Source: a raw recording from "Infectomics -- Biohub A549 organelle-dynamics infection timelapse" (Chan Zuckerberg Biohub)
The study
The archive films live A549 human lung adenocarcinoma cells carrying fluorescent reporters, in 3D over time, on Mantis, a combined label-free and light-sheet microscope, with and without flavivirus. With this marker there are 45 dengue fields (MOI 5, five wells) and 9 uninfected control fields (one well).

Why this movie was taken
It is one dengue field, well B4, from a systematic collection, not chosen for what it shows. Left panel: fluorescence, green = TOMM20 (mitochondria), magenta = pAL40 (viral infection reporter). From general knowledge, not the record, such sensors are anchored in the endoplasmic reticulum and move into the nucleus once cut by the viral protease. Right panel: label-free phase of the same field, one plane. There are 67 frames, 30 min apart, from 4 h to 37 h after infection (taking the archive's 'hours post perturbation' as the first frame); 0.227 µm per pixel. Fluorescence is a projection that may not span the cells' whole depth, reduced in size, gamma 0.7, fixed contrast; the brightest parts can saturate. Bleaching, drift and focus are uncorrected. Fields of one well can overlap, so they are not independent replicates.

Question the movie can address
Do the reporter's distribution, the mitochondria, and cell shape and number change over time after dengue virus is added, and if so when and in which cells?

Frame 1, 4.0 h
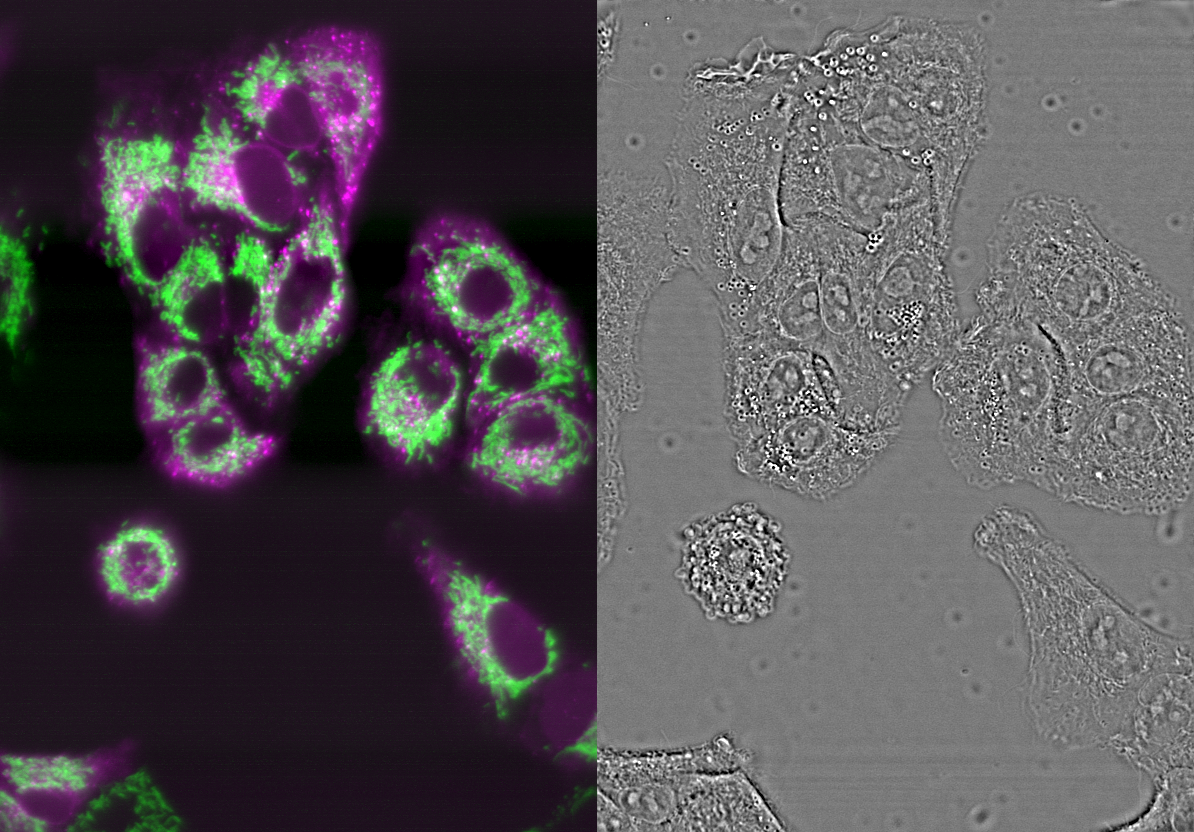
These A549 cells are lung-derived epithelial cells growing as small islands, and they give dengue virus the two things it needs: endoplasmic reticulum (ER) and energy. In other work, dengue enters by endocytosis, its RNA is translated at the ER into one polyprotein, and the viral protease NS2B-NS3 helps cut it before replication begins in remodelled ER membranes. If pAL40 works like similar sensors, that protease should also free the reporter from the ER so it enters the nucleus. TOMM20, an outer-membrane import receptor, reports mitochondrial shape; dengue has been found to alter mitochondrial fusion, in either direction.

At 4 h the cells look mostly as expected before much protease has built up. The reporter lies mainly in the cytoplasm, as haze and bright puncta, with a faint rim around one large nucleus that fits ER continuous with the nuclear envelope. Most nuclei are dim, but a few large ones, including that of the elongated lone cell, hold a moderate even signal. This is probably baseline leak or out-of-plane cytoplasm, so later change must be judged cell by cell. Mitochondria form dense perinuclear networks of short threads. The cells are spread, with clear nucleoli, except one isolated round, blebby cell, which may be poorly attached, stressed or dividing.

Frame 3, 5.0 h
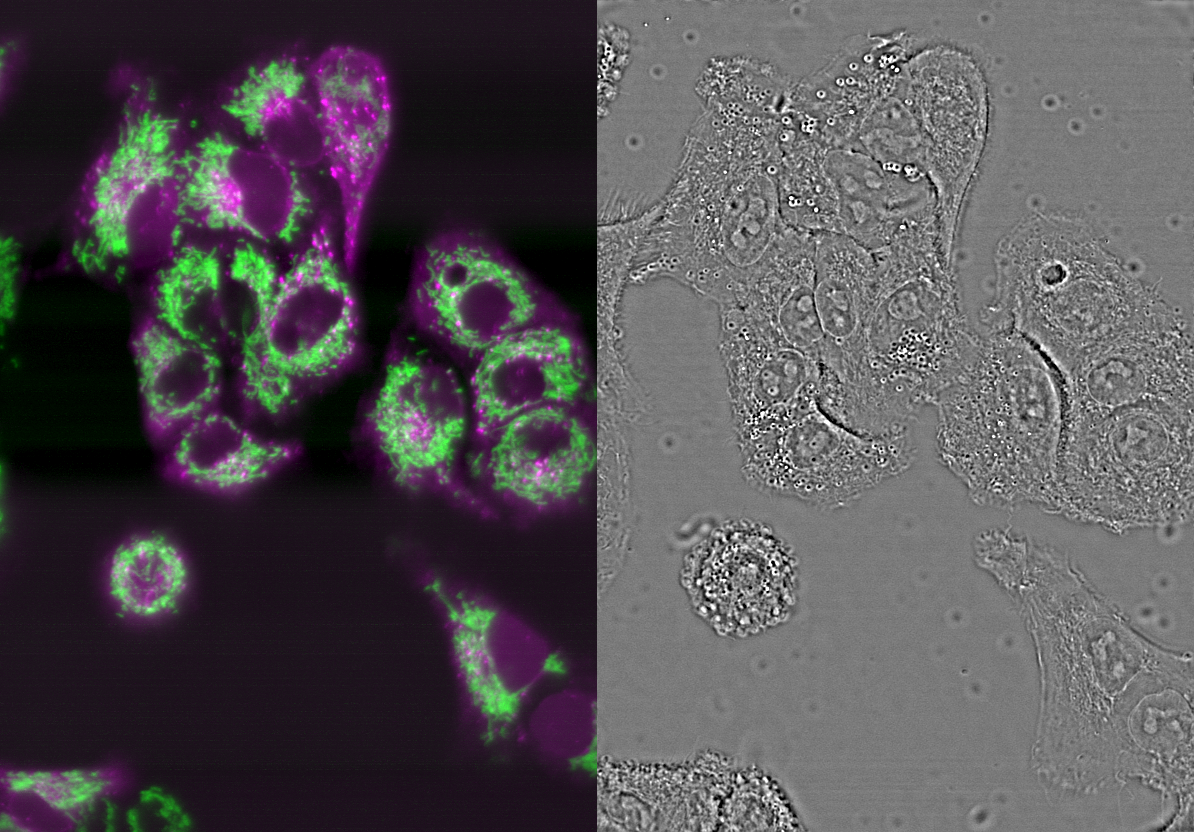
The reporter gives no clear sign of viral protease activity yet: the same large nuclei hold their moderate even signal, the others stay dim, and most reporter remains cytoplasmic. That persistence favours a cell-specific baseline, although very early cleavage is not excluded. Mitochondria remain threadlike networks with no general fragmentation or collapse.

The visible changes are in cell motility and membrane traffic. The reporter-rich cell at the edge of the larger island draws into a teardrop with a tapering tail, probably as it loosens its adhesions while staying connected. The lone elongated cell pushes a thin tip toward the neighbouring island by 4.5 h, then pulls it back into a blunt end. In that island, one cell gains a round, refractile compartment by 4.5 h; by 5 h it sits near the nucleus and excludes mitochondria. It may be a macropinosome or engulfed debris, and nothing ties it to infection.

The isolated round cell neither divides nor spreads, which makes mitosis somewhat less likely.

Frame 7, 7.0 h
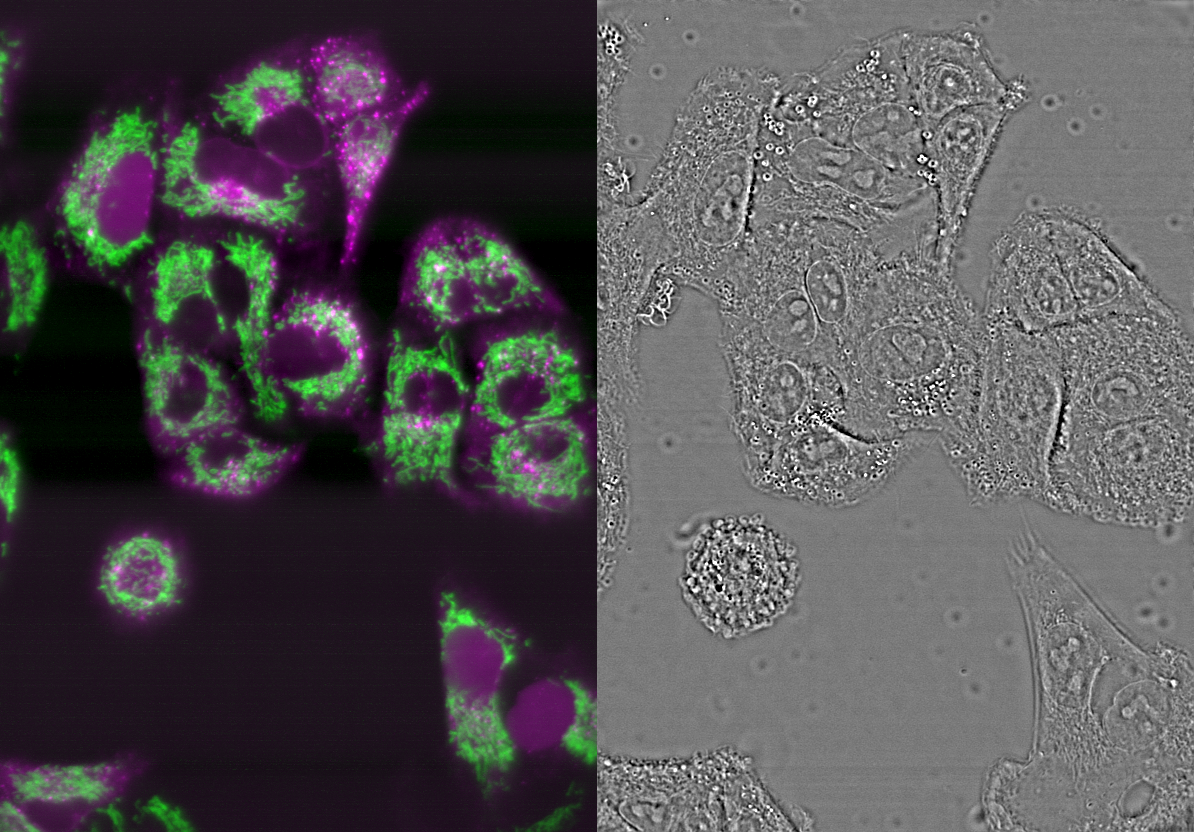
Two cells complete mitosis, showing that division continues in this dengue-exposed field. The reporter-rich teardrop cell and the cell that held the refractile compartment both round up by 5.5 h, and each becomes two daughters by 6 h. Rounding, driven by adhesion loss and cortical tension, makes room for the spindle; by 7 h the daughters have respread, with visible nucleoli. Both pairs inherit reporter and mitochondria. The teardrop's earlier drawing-in was therefore probably partly premitotic rounding, not only motility. The isolated blebby cell stays round throughout, so ordinary mitosis is now unlikely.

In the elongated cell at the larger island's outer edge, nuclear reporter strengthens gradually from 5.5 to 7 h and becomes more even. This is the first candidate for protease-released reporter, but the nucleus also shifts within the cell, so a change in depth or overlap could contribute. Most other island nuclei stay dim. Mitochondria reposition around nuclei but remain threadlike, without general fragmentation.

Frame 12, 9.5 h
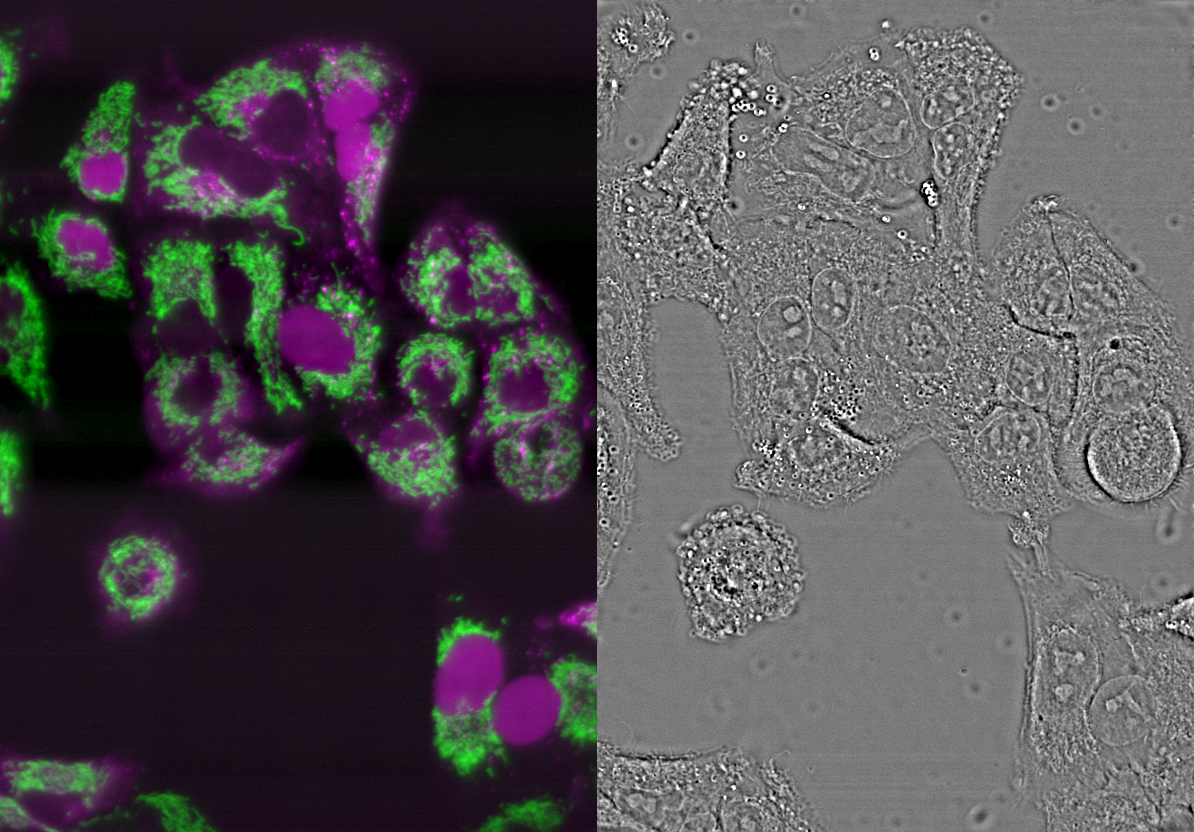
The reporter is now moving into the nuclei of particular cells, which fits early viral protease activity; in other work a similar ER-anchored sensor also starts entering nuclei about 8 h after dengue infection (PMC9640912). In the two daughters of the teardrop cell, nuclear signal emerges around 8 h and is strong by 9.5 h as cytoplasmic puncta thin out. The large cell in the middle of that island shows a slower rise without dividing. The lone elongated cell and its neighbour also brighten from their higher baseline. Other nuclei stay dim, so a field-wide brightness change is unlikely, and nuclei in the uninfected fields do not fill over the same hours, so spontaneous leak is unlikely too.

The outer-edge candidate cell rounds up at 9 h, its reporter disperses, and by 9.5 h both daughters have bright nuclei. That makes overlap a weaker explanation: the reporter behaves as a soluble protein released at nuclear envelope breakdown and re-imported. A neighbouring-island cell also divides by 8 h but leaves dim nuclei, so mitosis alone does not cause the shift.

Mitochondria scatter as short pieces in mitotic cells, as mitotic fission would produce, but remain threadlike in reporter-positive interphase cells. Another neighbouring-island cell rounds at 9.5 h, probably entering mitosis.

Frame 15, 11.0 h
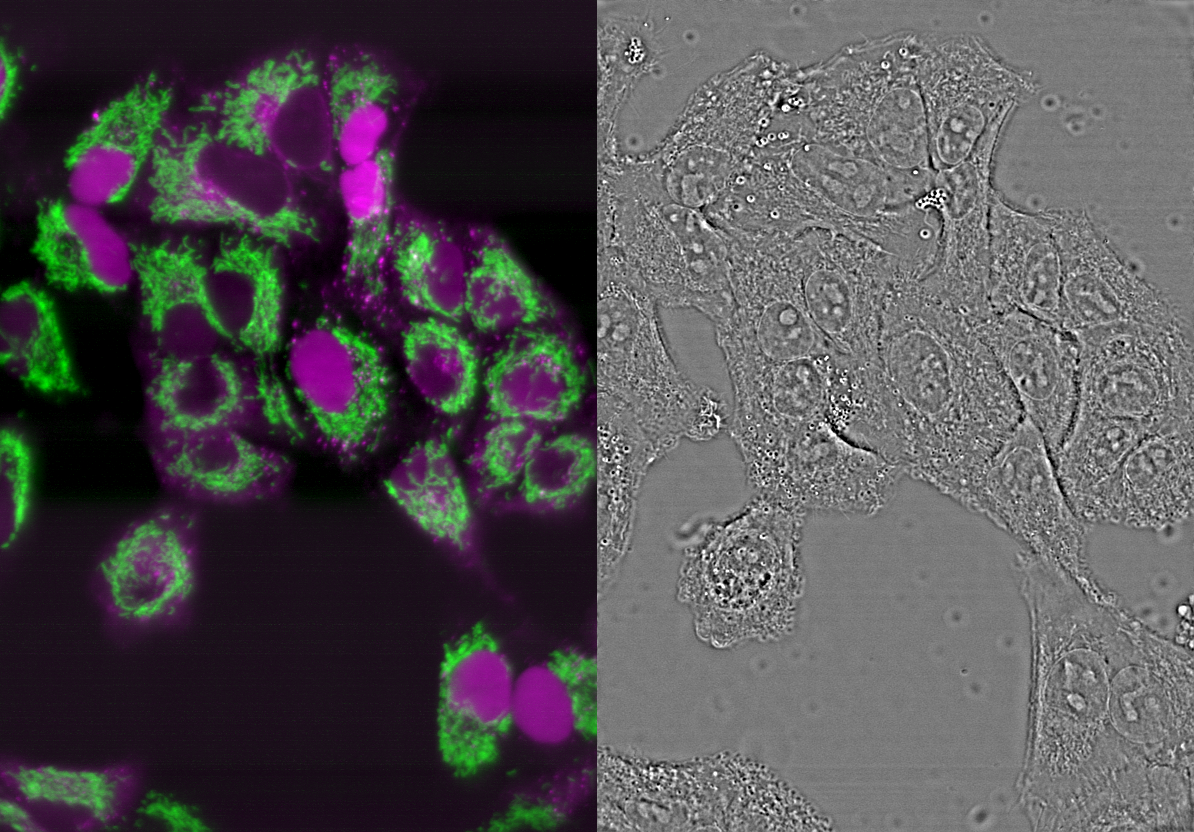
The reporter keeps accumulating in nuclei that were already positive, which fits continued protease cleavage and nuclear import rather than a brief leak. The teardrop cell's two daughters reach the brightest nuclear signal as their cytoplasm loses reporter. The large mid-island cell also strengthens, though it still keeps cytoplasmic puncta, probably uncleaved or vesicular reporter. The outer-edge daughters respread, and their uneven nuclei become smooth, evenly filled ovals by 10.5 h as the nuclei re-form and expand. Most other nuclei remain dim, and slight rises in the neighbouring island are too small to call.

The rounded neighbouring-island cell did enter mitosis: it splits by 10 h, and its daughters respread with dim nuclei, again separating division from reporter release. Mitochondria stay threadlike in positive and dim cells alike.

The isolated blebby cell loses its blebs and spreads a lamella from 10.5 h, touching the island by 11 h with its nucleoli visible. Delayed attachment or recovery now looks likelier than death.

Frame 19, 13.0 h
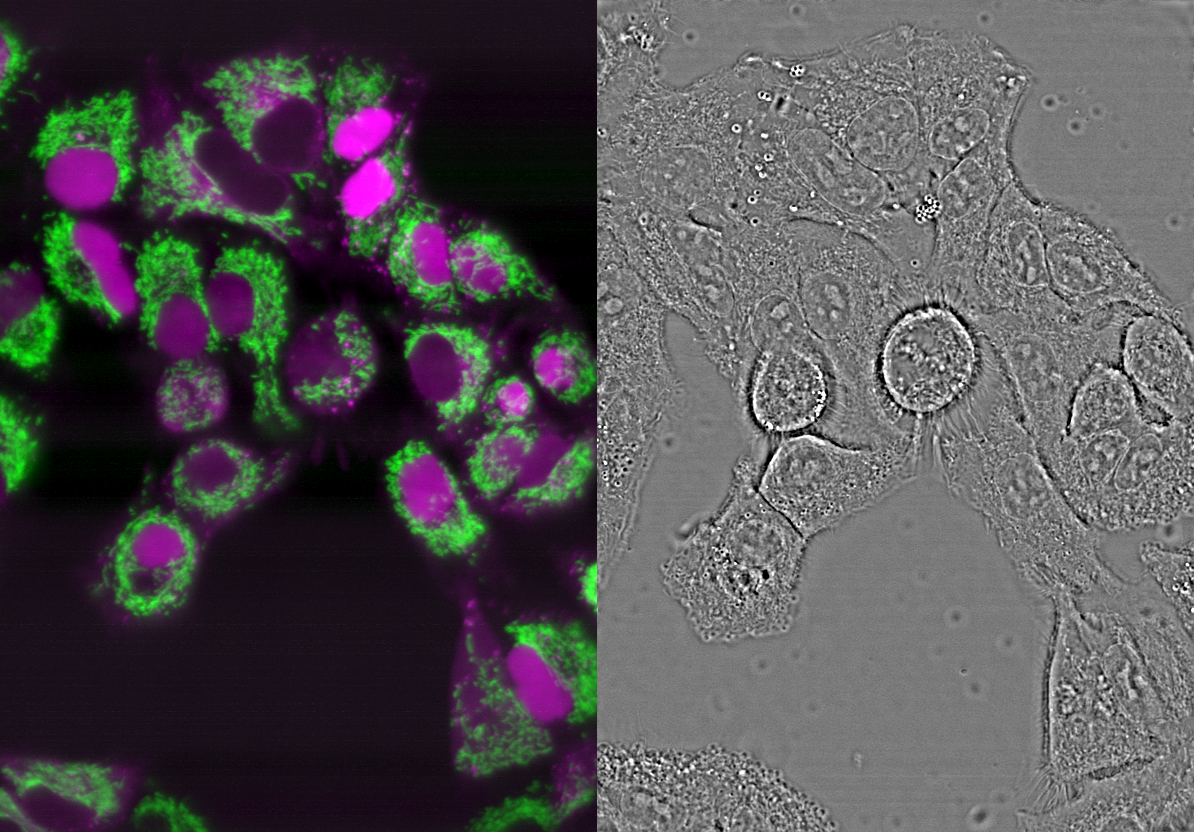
Reporter release is spreading to more cells, and infected cells still divide. The formerly isolated round cell shows a nuclear signal from about 12 h that is distinct by 13 h, while the island-edge cell nearby and two neighbouring-island cells also brighten, and the mid-island pair rises faintly. Two large nuclei in the upper island stay dark, so this is not a field-wide shift. In other work new dengue virions mostly appear later, so these are probably slower first-round infections, although timing alone cannot exclude spread between cells.

A neighbouring-island cell with moderate nuclear reporter rounds at 12.5 h and yields two bright daughters by 13 h. By then the large mid-island cell has rounded on retraction fibres: its nuclear reporter has spread through the cell, probably because the envelope opened, rather than being lost, and short mitochondria lie to one side. A dim neighbour rounds too. The lone elongated cell's nuclear pool also disperses before rounding, probably at mitotic entry. Interphase mitochondria remain threadlike, positive or not.

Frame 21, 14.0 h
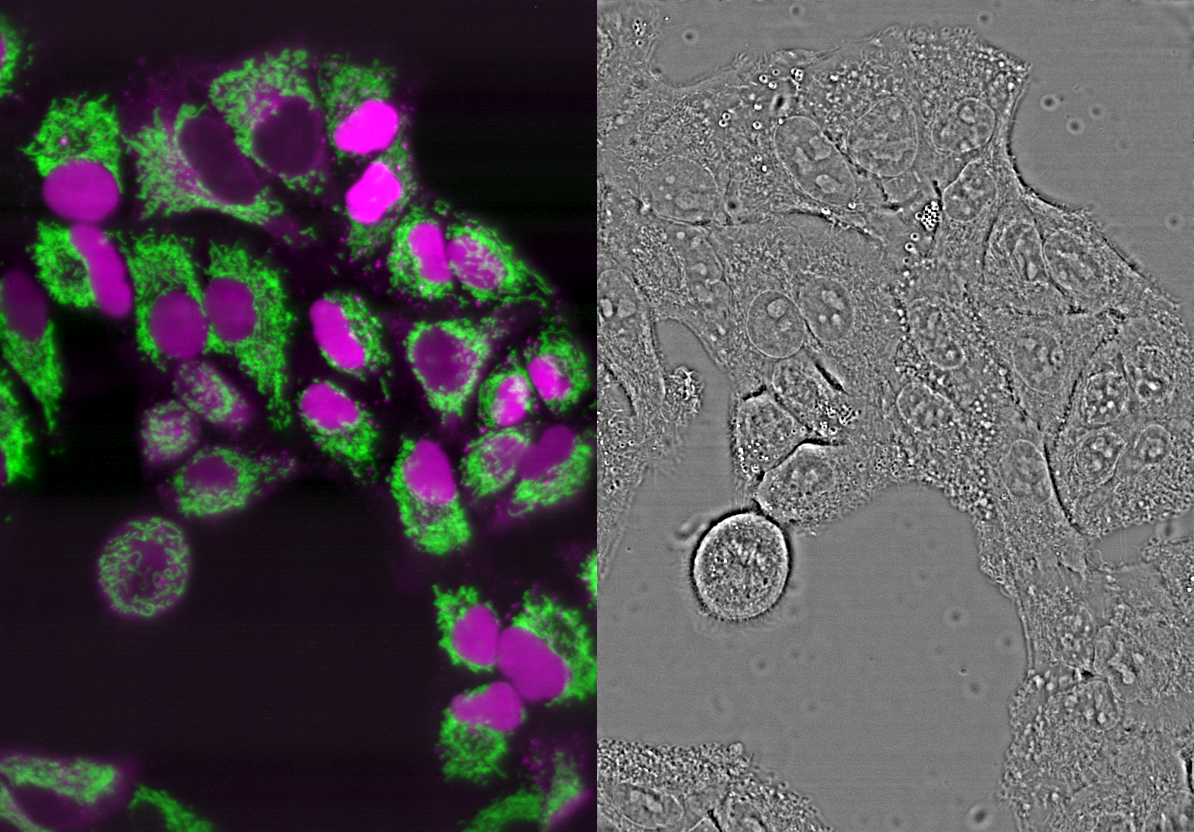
Dividing cells rebuild their nuclei and recapture the released reporter, so its loss during mitosis was temporary. The large mid-island cell splits by 13.5 h into two daughters that already have bright nuclei; by 14 h these are larger and smooth. Their brightness probably combines import of inherited, already cleaved reporter into small new nuclei with any continuing cleavage, so it is not by itself a jump in protease activity. Surface blebs fade as they respread. The lone elongated cell also divides by 13.5 h, confirming mitotic entry, and its daughters' nuclei refill by 14 h. The dim neighbour's daughters respread without comparable nuclear signal.

The formerly isolated cell, reporter-positive at 13 h, is round by 14 h with its nuclear pool dispersed and a central band that looks like aligned chromosomes. This fits metaphase and argues against early death. Its mitochondria remain curved threads, so mitotic fragmentation is not uniform here. The two upper-island nuclei stay dark, and interphase mitochondria remain networked.

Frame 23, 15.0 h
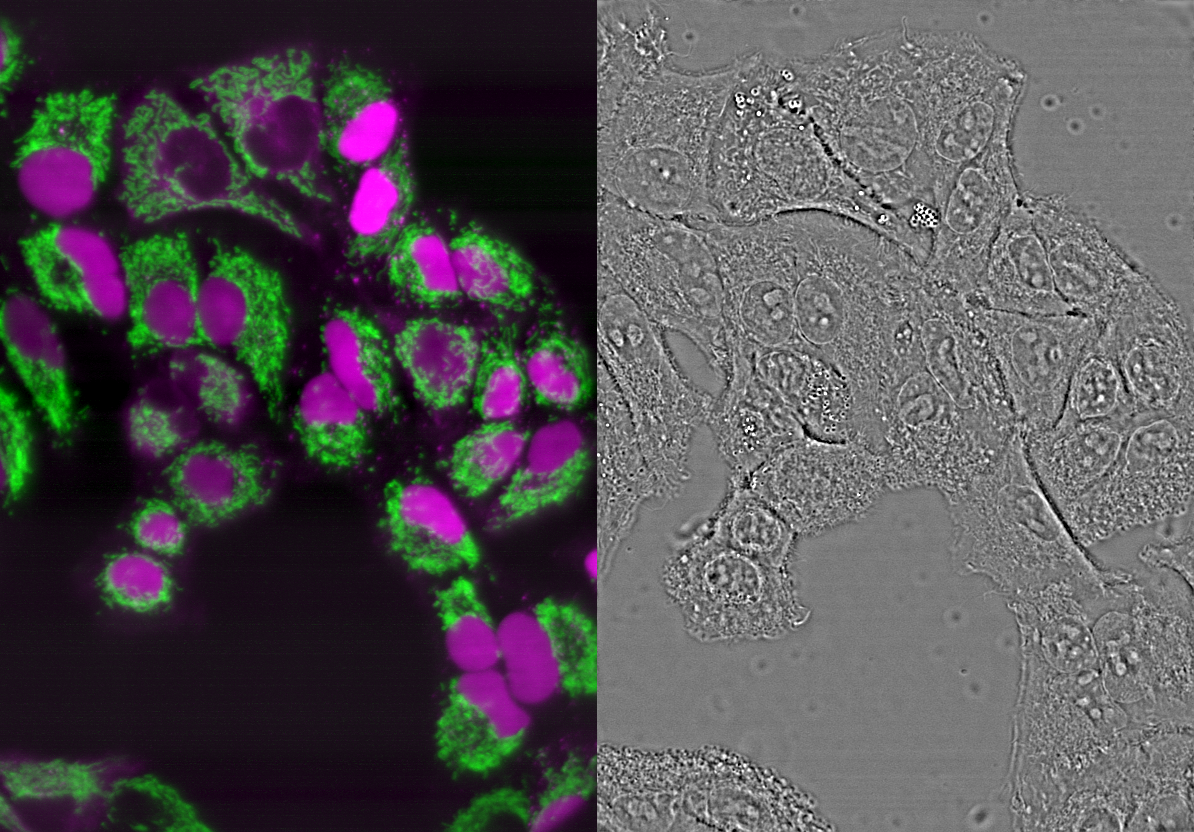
The formerly isolated cell completes mitosis, confirming the metaphase reading and showing that a reporter-positive cell can still segregate chromosomes and divide. By 14.5 h it has become two daughters, and by 15 h both have nucleoli and clear nuclear reporter. The released pool is probably being re-imported as their envelopes re-form, so this brightening need not mean new protease activity. One daughter spreads sooner over the open surface while the other stays compact, so their apparent size difference may partly reflect unequal spreading. Their mitochondria gather around the new nuclei, ending the dispersed mitotic arrangement.

The dim pair beside them offers a useful contrast: as those cells flatten, the diffuse haze gives way to nuclei that exclude reporter, with mitochondria to one side. Nuclear re-formation alone therefore does not fill a nucleus; it probably needs already cleaved reporter.

Elsewhere the pattern holds. The two daughters of the large mid-island cell slide back together until their nuclei abut, but keep separate mitochondrial networks, so there is no sign that their cytokinesis has failed. The two upper-island nuclei stay dark, and interphase mitochondria show no general collapse.

